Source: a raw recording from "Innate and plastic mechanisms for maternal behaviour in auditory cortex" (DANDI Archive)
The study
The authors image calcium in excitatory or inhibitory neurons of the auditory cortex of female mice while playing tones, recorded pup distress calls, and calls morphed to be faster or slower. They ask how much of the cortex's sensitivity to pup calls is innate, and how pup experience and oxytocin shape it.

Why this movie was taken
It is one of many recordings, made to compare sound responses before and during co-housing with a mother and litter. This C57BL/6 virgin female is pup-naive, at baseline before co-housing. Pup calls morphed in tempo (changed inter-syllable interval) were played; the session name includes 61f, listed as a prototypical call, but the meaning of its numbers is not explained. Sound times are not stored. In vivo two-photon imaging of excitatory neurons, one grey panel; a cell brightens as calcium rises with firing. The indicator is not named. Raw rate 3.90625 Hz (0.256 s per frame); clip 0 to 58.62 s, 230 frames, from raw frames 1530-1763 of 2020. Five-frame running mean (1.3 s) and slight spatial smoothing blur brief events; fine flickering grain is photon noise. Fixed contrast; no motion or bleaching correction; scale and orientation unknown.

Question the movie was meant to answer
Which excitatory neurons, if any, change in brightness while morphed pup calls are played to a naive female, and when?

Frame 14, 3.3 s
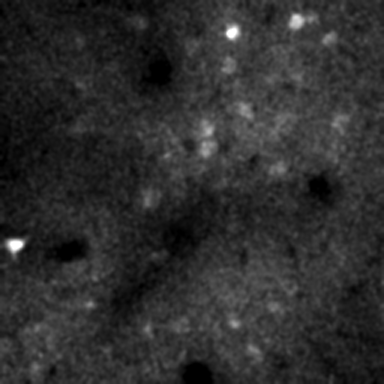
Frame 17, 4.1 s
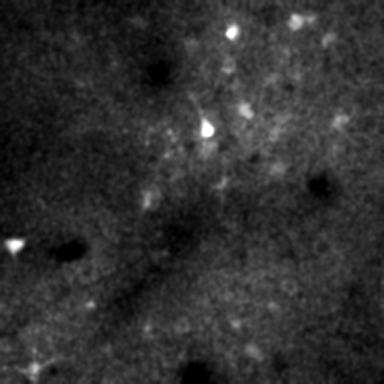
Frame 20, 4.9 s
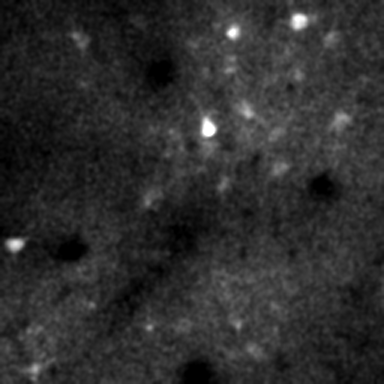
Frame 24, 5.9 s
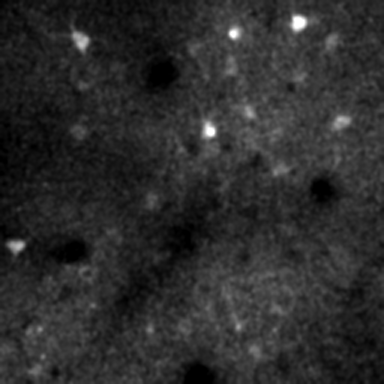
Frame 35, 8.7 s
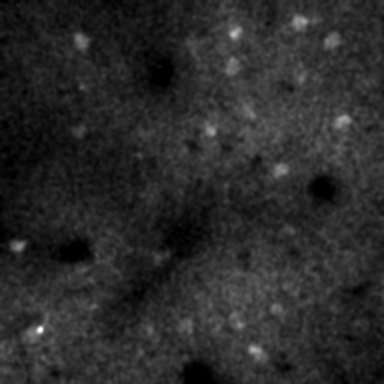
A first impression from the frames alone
Recurring local events recruit different bright members, but one dim body seems to join every time. Seen: near 4 s the central neuron dominates. Near 13 s the touching partner dominates and the central neuron stays near neuropil level. Near 33 s the central neuron and upper neighbour rise. Near 50 s the upper neighbour and a rounded body below are strong, beside an already saturated central neuron. The small body farther below emerges at the same place in all four episodes (close-ups at 4.1, 13.3, 33.5 and 50.2 s). Inference: the bright members may be selected variably, by call variant or recent history, within a network that has a reliable low-amplitude participant. That body could be a follower or hub cell, or simply a process or soma that reports local input. The background does not predict a mix of fixed and changing members. Four events is few, and the 33 s episode coincides with tissue movement.

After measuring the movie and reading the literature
Dim cell joins four cortical bursts, then mostly abstains
In a patch of mouse hearing cortex, different neighbouring cells lit up in successive bursts, and a faint spot that lit in the four largest of eight bursts in one movie lit in only one of fourteen in a second movie of the same patch, so it is not a member that joins every time.

The test that would settle what drives these events, alignment to sounds over the full recording, cannot be run: sound times are missing and only a minute per clip is available. The test that can be run came out against a fixed participant. The dim body joins 4 of 8 neuropil peaks in the main clip but 1 of 14 in a second clip of the same plane.

The changing membership is real. After registration and neuropil subtraction, the central neuron and upper neighbour rise near 4 s; the partner dominates near 13 s with the central neuron near baseline; the central neuron and upper neighbour rise near 34 s; the upper neighbour and round body rise near 50 s beside a clipped central neuron. The dim body is a genuine local signal: its steps at these four times exceed those at all 250 background sites, and the 34 s rise follows the movement and survives registration.

'Every time', however, describes the four largest of eight peaks. The dim body does not rise at 1.8, 25.6 or 47.1 s and is only marginal at 44 s. In rec_15981024, from the same mouse (registered correlation 0.96), it lights clearly at 12.8 s and stays within background at the largest peak, 24.1 s, and at 4.6, 50.4 and 58.4 s. Searching 25 nearby positions, or smoothing that clip further, does not recover it.

Some results favour structure. Dim rises correlate with neuropil rises in both clips, but several cells do the same. In 4 of its 5 events the upper neighbour rises too. In the main clip this pairing survives leaving out any one event (partial r 0.46-0.59); in the sister clip it vanishes without the 12.8 s event (0.53 to 0.01). It is therefore suggestive only, from one cluster in one mouse.

Seen: variable bright members and an occasional dim one. Untested: cause, sound dependence, shared input, and whether the spot is a soma or a process. The running mean blurs order, so 'follower' cannot be judged; averaging would not create a localized spot, but a short excerpt can make four joint rises look like a rule.

The source paper could not be opened; the record does not mention this. The nearest opened paper, PMC12685297, states that differing sparse ensembles answer repeats of one sound in mouse auditory cortex. PMC4697675 and PMC7224697 cover local states and unequal population coupling. Nothing general is left as new.

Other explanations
1. Reliable participant or hub (first reader). For: 4 of 4 largest events in the main clip, and dim rises correlate with neuropil rises in both clips (r 0.60 and 0.26, p 0.005). Against: 5 of 22 peaks overall, absent at the largest sister event; several other cells share the coupling. About 4%.

2. Neuropil bleed-through or halo. For: annulus neuropil rises at the same times. Against: a discrete spot survives subtraction and stays dark at 24 and 50 s in the sister clip and 47 s in the main, when neuropil or the central neuron is bright. About 4%.

3. Motion or focus artefact. For: slow shift at 30-33 s, and axial drift cannot be corrected in one plane. Against: four rises at one place, the 34 s rise follows the shift maximum, and the reference cell does not rise comparably there (+79 at frame 135). About 2%.

4. Stimulus-specific tuning sets membership, so the sister clip's different calls silence the dim body. For: membership differs between events. Against: nothing decisive; sound times are missing. About 5%.

Separate question of identity: the spot may be a dendrite or soma edge of an out-of-plane cell (small, elongated, with a tail at 50 s); not separable without a z-stack and compatible with the main explanation.

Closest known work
Nearest opened: PMC12685297 (passages). Same: states that repeats of one sound in mouse auditory cortex activate different sparse ensembles. Differs: identified cells, known sound times, tones and holographic stimulation. What is left as new: nothing general, only a description of one cluster in one mouse.

PMC4697675 (opened in full). Same: local mouse auditory cortex activity falls into a few states. Differs: model abstract, no event-by-event membership.

PMC7224697 (opened in passages). Same: neurons differ in population coupling (citing Okun et al. 2015). Differs: visual cortex and a model, long-term plasticity.

PMC13171287 (abstract only). Same: 'choristers' and 'soloists'. Differs: macaque V1 and V4.

PMC2214813 (abstract only). Same: sparse sound representation in unanesthetized auditory cortex. Differs: cell-attached recording.

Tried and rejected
A fixed robust-z threshold of 4 missed the 13 s dim rise (3.2), because a small rise at 10 s lifted its baseline, and passed the other three; the background-site test replaced it. By that z test the dim body scores 3 of 8 and 1 of 14. An earlier draft said that the dim-upper coupling holds in both clips; leaving out one event removes it in the sister clip, so the claim was narrowed. The dim body also shows small excess steps at 44 s (main, p 0.03) and 35.8 s (sister, +53, p 0.02), below the 99th percentile; with 22 peaks tested some such values are expected. rec_15981036 was dropped because the cluster could not be matched.

PROCESSING: the five-frame (1.3 s) mean of the main clip blurs timing and can make successive rises look simultaneous, so order and follower roles are not testable. It cannot create a localized spot at one place. The minute-long excerpt could produce the 'every time' impression by chance, since only four events were chosen. Clipping hides further rises of the central neuron, so its counts are minimums.

